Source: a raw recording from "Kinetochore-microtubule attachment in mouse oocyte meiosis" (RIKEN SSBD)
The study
The authors ask how the stability of attachments between kinetochores and spindle microtubules is controlled in space and time during meiosis I in mouse oocytes, looking at bivalent (paired chromosome) stretching, Aurora B/C kinase and the phosphatase PP2A-B56.

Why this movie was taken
It is one of a set of recordings of oocytes expressing 3mEGFP-PP2A-B56ε, with or without monastrol, an inhibitor of the spindle motor Eg5. The set appears to have been made to follow the phosphatase with and without normal spindle forces. Which condition this oocyte had is not recorded. Left: fluorescence, a maximum projection of 25 confocal planes 1 µm apart, so depth is lost; green is the fusion, magenta is not named and marks chromosomes or kinetochores. Right: transmitted light, middle plane only. Field 30 µm; 42 frames about 15.1 min apart, 0 to 617.5 min; 12 are missing and black. The stage at the first frame is not recorded. Whole-field jumps are probably re-centring. Contrast is fixed per channel for this movie, so a weak channel may show mostly background; bleaching is uncorrected.

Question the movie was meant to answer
Where is PP2A-B56ε relative to the chromosomes, and does its signal there change over time?

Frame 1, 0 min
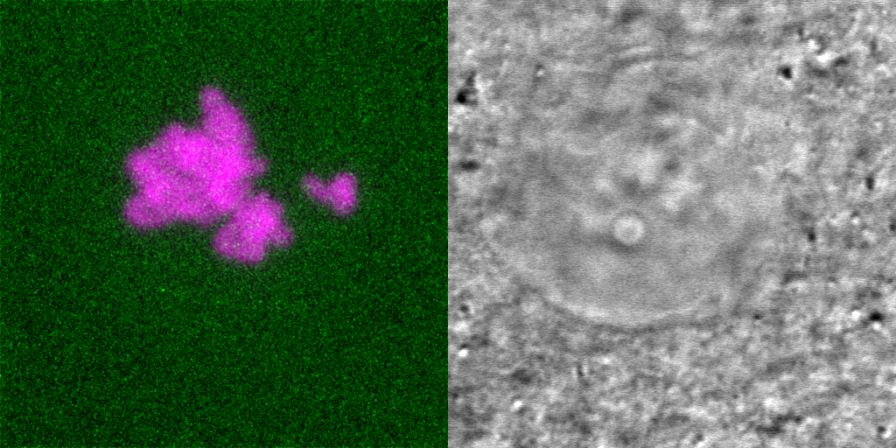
This mouse oocyte is most likely at or just after nuclear envelope breakdown, at the start of meiosis I. A smooth, granule-poor region about 20 µm wide still has a distinct curved rim on one side but blurs into granular cytoplasm elsewhere, and the fusion already fills it, whereas in other oocytes of this set the intact nucleus excludes the fusion. The small round body inside may be a nucleolar remnant.

A mouse oocyte carries 20 bivalents, each a pair of homologous chromosomes held together by crossovers. Normally, microtubules assemble around them without centrosomes, Eg5 helps push the spindle into two poles, and kinetochores capture microtubules so that homologues are stretched toward opposite poles. Aurora B/C phosphorylates kinetochore proteins and destabilizes attachments; PP2A-B56 opposes it. In other work BubR1 recruits B56 to kinetochores, while Sgo2 recruits it to the neighbouring centromeres, where it protects cohesin (PMC7072534); in human cells the motif that binds Sgo2 is unique to B56α and B56ε (PMC6398977). The experiment asks where and when the phosphatase accumulates; monastrol, if present here, would weaken the pulling forces.

The bivalents are still gathered in one lobed clump with a smaller group against it and one small body, probably a single bivalent, lying apart; no plate has formed. The second marker fills whole chromosome bodies, so it reports chromatin rather than kinetochores. PP2A-B56ε shows only diffuse, noisy signal with no convincing kinetochore foci, so it is either not yet concentrated there or too weakly expressed to detect.

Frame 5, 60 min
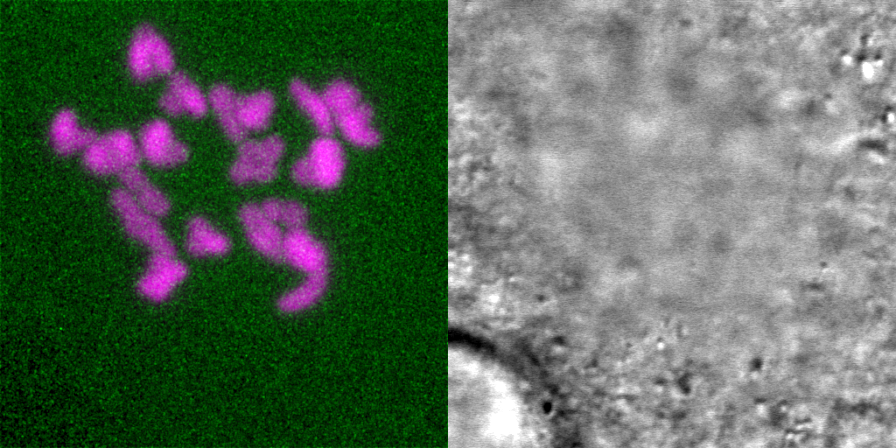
The bivalents have separated from one another and spread through the former nuclear region, consistent with early prometaphase I. At 15 min the clump was already longer and looser; by 60 min it has become mostly distinct bodies scattered across about 20 µm, though the intervening steps were not recorded. Several show cross, ring or V shapes, as expected of homologues held together by crossovers. In other mouse oocytes, microtubules growing around the chromosomes push them outward at this stage, so that is probably the cause here.

The bivalents share no stretching axis and form no plate, so there is no sign of a bipolar spindle pulling homologues apart. Normal early prometaphase and monastrol treatment both remain possible. The nuclear rim is gone, supporting nuclear envelope breakdown.

PP2A-B56ε still forms no clear kinetochore foci. Its signal drops over a large round inclusion, probably an injection oil droplet, suggesting that some of the diffuse signal is genuinely cytoplasmic fusion.

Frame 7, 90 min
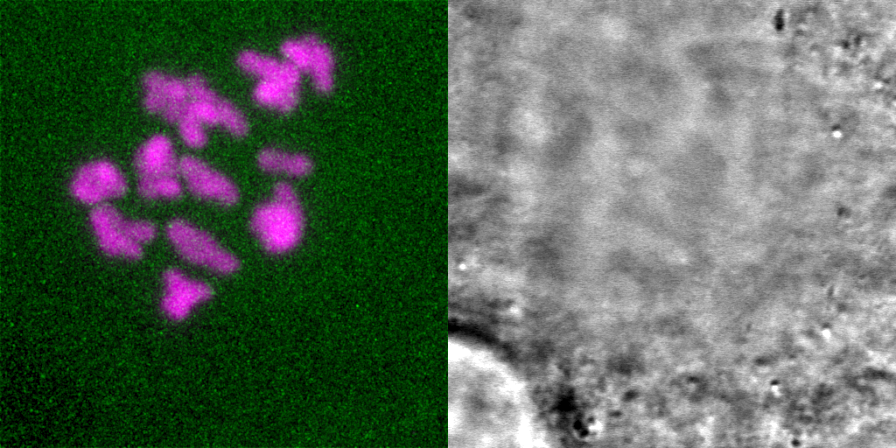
The bivalents are still in prometaphase, but they are being reoriented and drawn slightly closer together. Their scatter has narrowed in one direction, from about 18 to 15 µm, while staying about 21 µm long, and the open, ring-like arrangement has gone. Several now appear as compact rods, and at least two near the middle lie parallel, at an angle across the long direction of the group. This could be the first sign of kinetochores engaging microtubules along a shared spindle axis. However, other bivalents point elsewhere or are seen end-on, and no plate has formed, so chance rotation is an alternative. Individual bivalents cannot be matched across the 30 min gap.

Without a tubulin marker, neither this weak shared orientation nor the granule-poor zone around the chromosomes establishes a bipolar spindle, so the monastrol question stays open.

PP2A-B56ε remains diffuse: the few specks at bivalent ends are no stronger than the noise, so kinetochore recruitment is still not demonstrated.

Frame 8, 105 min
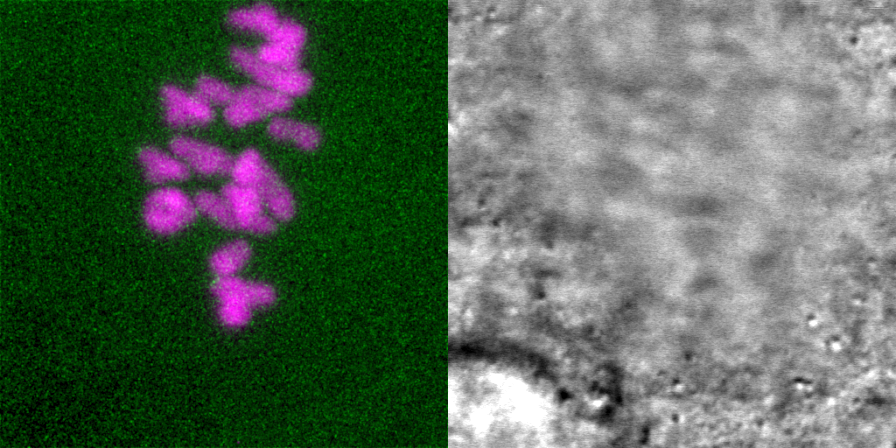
The bivalents are gathering into an elongated band, a step beyond the loose scatter of 90 min and consistent with mid-prometaphase. The group has narrowed from about 15 to 12 µm across while its length stays at 21–22 µm, so it is being drawn in from the sides rather than stretched out. Several rod-like bivalents now lie side by side with their long axes roughly across the band, strengthening the weak shared orientation noted earlier.

In other mouse oocytes, bivalents move along the surface of the early, still rounded spindle to the rim of its future equator and form such a belt there before the spindle elongates (PMC12457643). A similar process is probable here, with the spindle axis running across the band. Rotation of the whole group could also narrow its projection, and some bivalents remain misaligned, including a round one with a dim centre. The arrangement makes bipolarity more plausible, but does not exclude monastrol.

PP2A-B56ε remains mostly diffuse. Faint specks at the tips of a few bivalents could be early kinetochore recruitment, but they barely exceed the noise.

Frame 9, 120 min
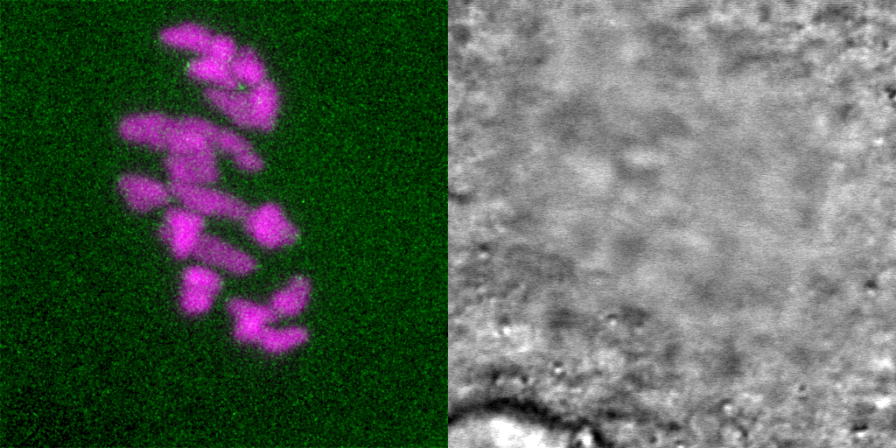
The bivalents are still in prometaphase, turning within the belt rather than gathering further: the group remains about 12 by 22 µm, but more of its members now lie as slanted, roughly parallel rods across it. The round bivalent with a dim centre is no longer recognisable, so it has probably turned or changed shape. Some rods look longer, but overlap in the projection prevents a claim of stretching. Shared orientation favours forces along a common spindle axis, yet several compact or differently angled bivalents remain and there is no tight plate. Monastrol is not excluded.

PP2A-B56ε now shows its most convincing local signal so far: a few small foci, two in the upper cluster and fainter ones at the tips of lower rods. Mouse chromosomes are telocentric, so kinetochores sit near their ends, and these foci probably mark early recruitment there, where the phosphatase could counter Aurora B/C. Most ends still lack a focus, and without a kinetochore marker their identity remains provisional.

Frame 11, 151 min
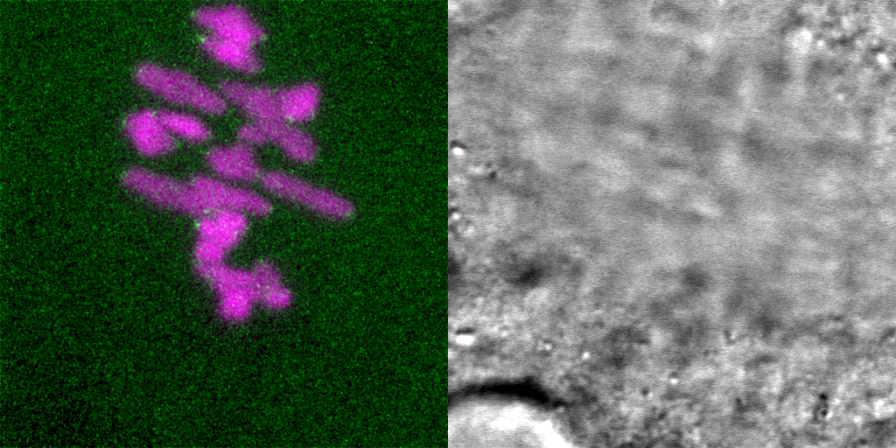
The bivalents are probably coming under stronger opposing pulls along the shared spindle axis, while still failing to form a plate. The group widens steadily along that axis, from about 12 µm at 120 min to 13 µm at 136 min and 14–15 µm at 151 min, and gaps open in its middle. Several bivalents now lie as slender, nearly parallel rods; two well-isolated ones measure about 6–7 µm, against about 4.5–5.5 µm for the clearest rods at 120 min. Homologues pulled toward opposite poles would stretch like this, but rotation into the image plane could also lengthen their projection, and individuals cannot be traced securely.

Other bivalents remain compact, and those at both ends of the belt are clumped, so attachment and alignment are uneven. Shared stretching would favour bipolar forces and argue against strong monastrol inhibition, without excluding it.

PP2A-B56ε foci at bivalent tips and edges are becoming more numerous: about twice as many stand out as at 120 min, and the strongest are somewhat brighter, although the diffuse signal does not rise. The phosphatase is therefore probably accumulating at kinetochores or the centromeres beside them while bivalents begin to stretch, though many ends still lack a focus.

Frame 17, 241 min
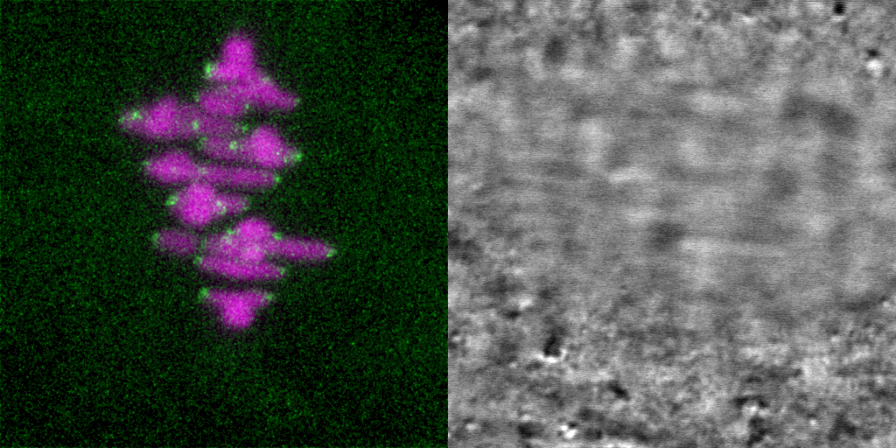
The bivalents have probably become bi-oriented on a bipolar spindle, but are not yet tightly aligned at its equator. The gaps of 151 min have closed, and by 211 min the bivalents form a belt about 11 µm wide, most lying across it; at 241 min some protrude again, widening it to about 14 µm. This suggests they are still shifting along the spindle axis. Streaks in the granule-poor zone turn with the bivalents, probably spindle fibres. Another oocyte of this set shows what weak bipolar force looks like: its bivalents stay in a ring with foci facing inward, as on a monopolar spindle. Strong, sustained monastrol inhibition therefore looks unlikely here.

PP2A-B56ε is now clearly recruited: foci cap many bivalent tips and brighten further by 226–241 min without becoming clearly more numerous; the steep rise fell in the unrecorded gap. The bivalent at one end of the belt carries foci on opposite sides while its chromatin bulges outward, as expected of homologous kinetochores pulled apart. At these telocentric ends kinetochore and centromere lie too close to separate here, so the foci could mix a BubR1-bound pool that counters Aurora B/C and stabilizes attachments with an Sgo2-bound pool that protects centromeric cohesin. Foci alone do not show activity.

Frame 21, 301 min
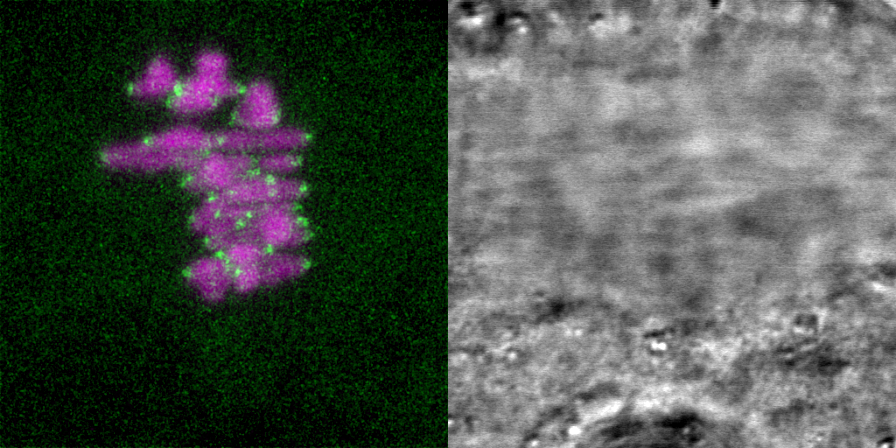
The bivalents are still being pulled along a shared spindle axis, and alignment is improving only in part of the belt. Through 271–286 min one half shifts toward one pole, skewing the belt. By 301 min the other half has packed into a band about 8.5 µm wide, and the belt has shortened from about 20 to 17 µm. On the side facing one pole, many bivalent tips now lie in a nearly straight row. At least one long bivalent still protrudes several micrometres toward the opposite pole, and three bulging ones sit loosely at one end, so this is late prometaphase. Homologues have not separated.

PP2A-B56ε foci become brighter and more numerous by 286–301 min, despite any bleaching, so recruitment is probably still rising. A fainter signal also begins to cover the bodies of the bivalents. Recruitment is uneven: the triangular end bivalent carries a much stronger focus on one side through 286 min, and the protruding one's leading tip is weak at 301 min. Unequal attachment or tension could explain this, as could overlap in the projection. Bipolar alignment continues to argue against strong monastrol inhibition.

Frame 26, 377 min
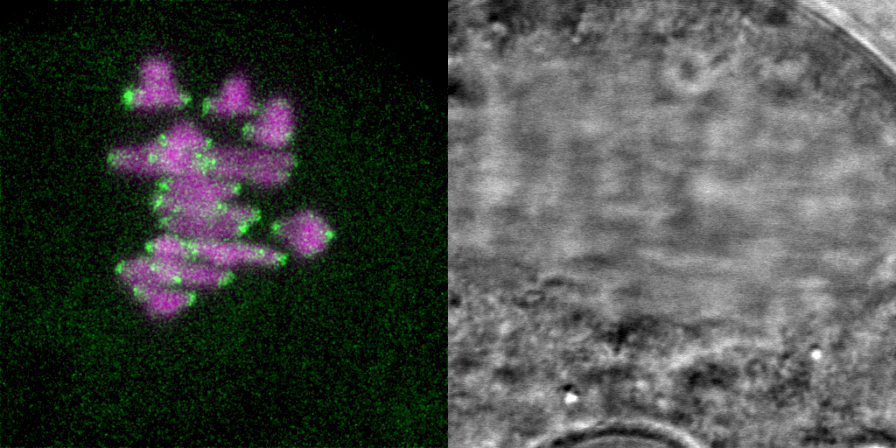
The bivalents remain under opposing pulls, but the belt has lost alignment instead of tightening into a plate. The straight row of tips at 301 min breaks up by 316 min. By 377 min a rounded bivalent sits apart toward one pole, about 7 µm from the belt's middle, with foci on opposite sides about 4 µm apart along the spindle axis. It may be bi-oriented yet unevenly pulled, or its attachments may be turning over. Three bivalents at one end bulge outward from a base tipped by foci. No homologues have separated. Why alignment loosens is unclear.

PP2A-B56ε remains concentrated at bivalent tips, with foci at least as prominent as at 301 min. It now also spreads over the chromatin: the bodies of the bivalents, including the outward-bulging arms of isolated ones, stand out increasingly from the cytoplasm, while the chromatin marker does not brighten. This second pool probably lies along the chromosome arms, although out-of-focus foci in the projection add some light; what recruits it is unknown. An end bivalent still carries one much stronger focus even when isolated, making overlap with a neighbour less likely.

The group also lies about 2 µm nearer the closest cell surface, possibly early spindle migration, although rotation or a focus shift could mimic it.

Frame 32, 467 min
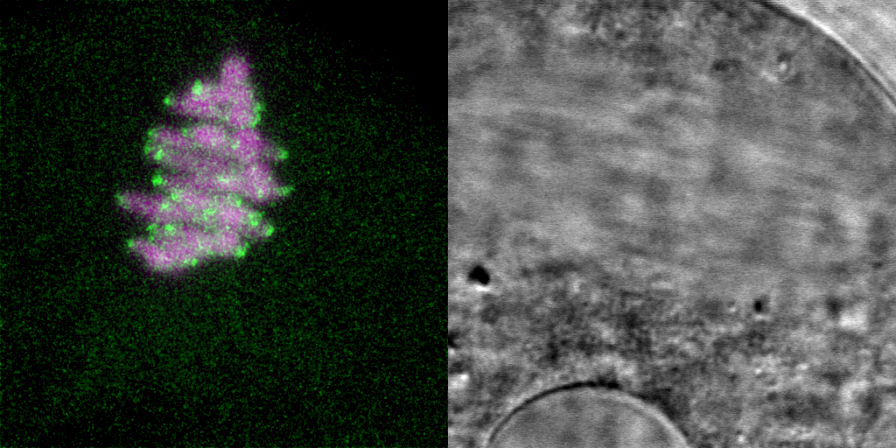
The bivalents have recovered much of their alignment under continuing bipolar pulls, so the disorder at 377 min was temporary, as expected if attachments are still being corrected. By 392 min the outlying rounded bivalent, if it is the one still recognisable by its shape, has moved from about 7 to 4 µm from the belt's middle; it stays on that side through 452 min and cannot be picked out at 467 min. The belt narrows from about 15 to 10–12 µm, and its loose end bivalents pack in. Tips lined up facing one pole at 452 min are ragged again at 467 min, so the bivalents still shift along the spindle. No homologues have separated.

PP2A-B56ε foci persist on both pole-facing sides without a clear overall rise or fall, so better alignment has not removed them. The signal over the bivalent bodies, however, grows by roughly half to about 422 min and then levels off, while the chromatin marker hardly changes. In other work PP2A-B56 accumulates as Cdk1 and Plk1 activities rise toward metaphase I (PMC7072534); whether the arm-associated pool follows the same timer is a guess. The lopsided focus on an end bivalent persists to at least 452 min, favouring a lasting difference between sister-kinetochore pairs.

The group lies about 2 µm nearer the surface, but the droplet approaches too, so rotation or refocusing could explain this.

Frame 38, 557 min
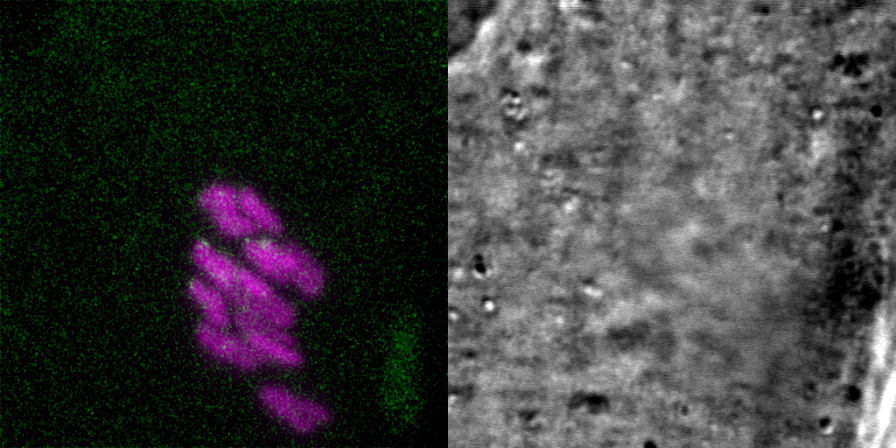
The homologues have probably separated: anaphase I most likely falls between 527 and 557 min, across one missing frame. Before it, the bivalents stay under bipolar pulls. The belt skews at 482 min, then by 512–527 min many bivalents are long parallel rods. A few short, teardrop-shaped bodies point a focus-tipped end toward one pole; they could be bivalents partly hidden by neighbours or homologues already parting.

At 557 min a smaller set of compact, smooth-edged chromosomes remains, mostly parallel, with one apart; they cover about two-thirds of the former area and carry about 60% of the former chromatin signal. This is probably one of the two sets, but the other set and a polar body are not identifiable, and the large shift of view prevents tracing.

PP2A-B56ε keeps its foci through 527 min, including the stronger one near the belt's end, and still coats the bivalent bodies. By 557 min almost all foci and most of the coat have gone. Chromatin as bright per area as before and a persisting diffuse signal argue against focus loss or bleaching alone, so the phosphatase probably left the chromosomes as checkpoint signalling and Cdk1 activity fell. A faint fusion-positive patch about 6–7 µm long and 2 µm wide lies near the cell surface, parallel to the chromosome row and about 11 µm from it. It may be spindle midzone, since PP2A-B56 works with KIF4A at the anaphase central spindle in other cells (PMC7108865).

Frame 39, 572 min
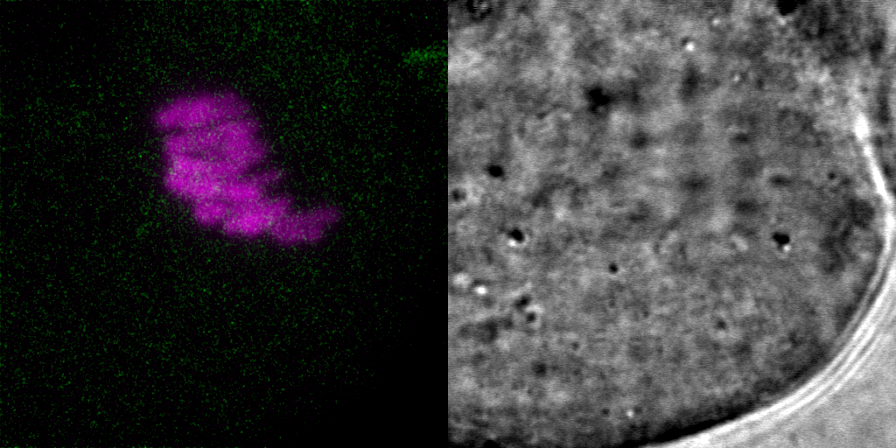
The separated chromosomes are gathering into one compact mass, as expected of a set in late anaphase or telophase I. The gaps of 557 min have mostly closed, the chromosome that lay apart has joined the others, and the group has shortened from about 17 to 14 µm, although a tilt could also shorten it. In other mouse oocytes, anaphase chromosomes cluster as Cdk1 activity falls, without rebuilding a nucleus before meiosis II; that probably applies here.

PP2A-B56ε has lost even the few weak tip foci left at 557 min, while weak diffuse cytoplasmic signal persists, supporting dispersal from kinetochores rather than loss of the fusion. Those last foci faced the oocyte interior, with arms trailing toward the surface, so this is probably the retained set. The fusion-positive patch stays on the trailing-arm side as the chromosomes turn. In another oocyte of this set, a similar body lies between the egg's chromosomes and those of its polar body, so midzone or midbody material is the likelier reading here, though the patch is partly out of view and no sister set or polar body is identifiable.

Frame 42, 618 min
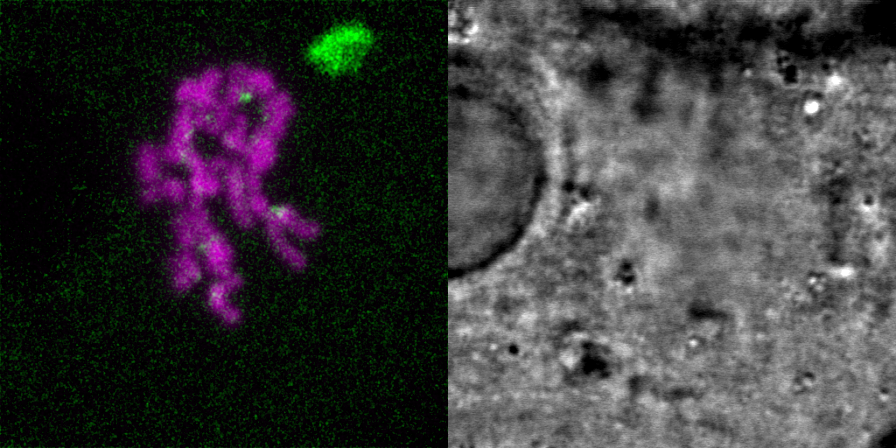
The oocyte has probably entered meiosis II: between 587 and 618 min the compact chromosome mass opens into separate, branched chromosomes. At 587 min it was still a tight bar about 13 µm long and 6 µm wide; by 618 min the chromosomes spread over about 12 by 17 µm, with no plate and no sign of a nucleus, as expected of prometaphase II. At the edge, one V-shaped chromosome carries a PP2A-B56ε focus at its apex, fitting sister chromatids joined at a telocentric centromere after homologue separation, with arm cohesion gone.

PP2A-B56ε is therefore returning to kinetochores or centromeres, though its foci are few and uneven, and the chromosome bodies have not regained their signal. Its loss in anaphase was reversible, probably because recruitment resumes as Cdk1 activity rises again. Another oocyte of this set regains foci at a similar interval after anaphase.

The fusion-positive patch, now wholly in view, is a compact body about 4–5 µm long near a dark boundary, several times brighter than the longer, fainter strip of 557 min. Shortening and brightening are what a spindle midzone compacting into a midbody would show, and the other oocyte's body, lying between egg and polar body, also brightens. Still, the patch was cropped in between, its depth may have changed, and no polar body chromosomes are visible.

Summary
In mouse oocyte meiosis I, spindle microtubules pull the paired homologues of each bivalent toward opposite poles. Aurora B/C destabilizes kinetochore attachments and PP2A-B56 opposes it. Here, bivalents clumped near nuclear envelope breakdown (0 min) spread apart by 60 min, then gathered into a belt by 105 min. By 241 min most lay along a shared axis with kinetochore-like foci toward both poles, so they were probably bi-oriented; strong, sustained monastrol inhibition is unlikely, although the condition is unrecorded. Alignment then fluctuated: one bivalent lay far off the belt at 377 min, and order had largely returned by 467 min. PP2A-B56ε accumulated at bivalent tips through prometaphase and later over the bivalent bodies too. Homologues probably separated between 527 and 557 min, when most foci and the signal over the chromatin disappeared and a smaller chromosome set remained. That set compacted by 587 min, then opened into branched chromosomes with a few foci by 618 min, without a visible nucleus, suggesting entry into meiosis II. The sister set and a polar body were never identified, and the spindle was seen only as probable unlabelled streaks.

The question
The movie answers partly. PP2A-B56ε concentrates at bivalent tips, where telocentric kinetochores and centromeres lie, above a diffuse cytoplasmic pool that fades over the recording, and both local signals change. Foci are undetectable at 0–90 min, doubtful at 105 min, few at 120 min and about twice as many by 151 min, clear on many tips by 211–241 min and more prominent by 286–301 min. They persist to 527 min without a clear further trend, almost all vanish by 557–572 min, and a few return by 618 min. A second, broader signal over the bivalent bodies becomes visible around 300 min, rises steeply to about 422 min, stays high to 527 min and collapses with anaphase. The chromatin marker does not rise with it, and isolated arms carry it, so it is not simply leakage from that marker; blur from the foci may add to it. Both rises occur despite any bleaching. Missing frames hide the steepest rise and the loss. Without separate kinetochore and centromere markers or a recorded treatment, the movie cannot tell BubR1-bound from Sgo2-bound phosphatase, nor establish its activity, its effect on attachment stability or the effect of monastrol.

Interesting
1. An end bivalent carries one focus much stronger than its partner, recognisable through 286 min; a similar one near that end persists to 527 min. Sister-kinetochore pairs may differ in size, attachment or tension. Confidence is moderate, because identity is not secure throughout. Three-dimensional tracking, normalised to a kinetochore protein, with BubR1, Sgo2 and cold-stable microtubule staining, would test this.

2. Alignment loosened around 377 min and then recovered, while foci stayed strong and the signal over the bivalent bodies kept growing. Visible recruitment therefore did not ensure steady alignment; attachments may keep turning over. Confidence in the disorder and the spreading signal is good, but low for their causes. Live tubulin and kinetochore imaging across fusion doses, with B56 mutants unable to bind BubR1 or Sgo2 and staining of endogenous B56ε on arms, could separate normal correction and recruitment from overexpression.

3. A fusion-positive strip about 6–7 µm long at 557 min and a brighter body 4–5 µm long at 618 min are probably the same structure, on the trailing-arm side of the chromosomes. Another oocyte of this set has a similar body between egg and polar body chromosomes, so compacting midzone or midbody material is likely; an aggregate is not excluded. Confidence is moderate. Tubulin, midbody and membrane markers, endogenous B56ε staining and an EGFP-only control would test it.

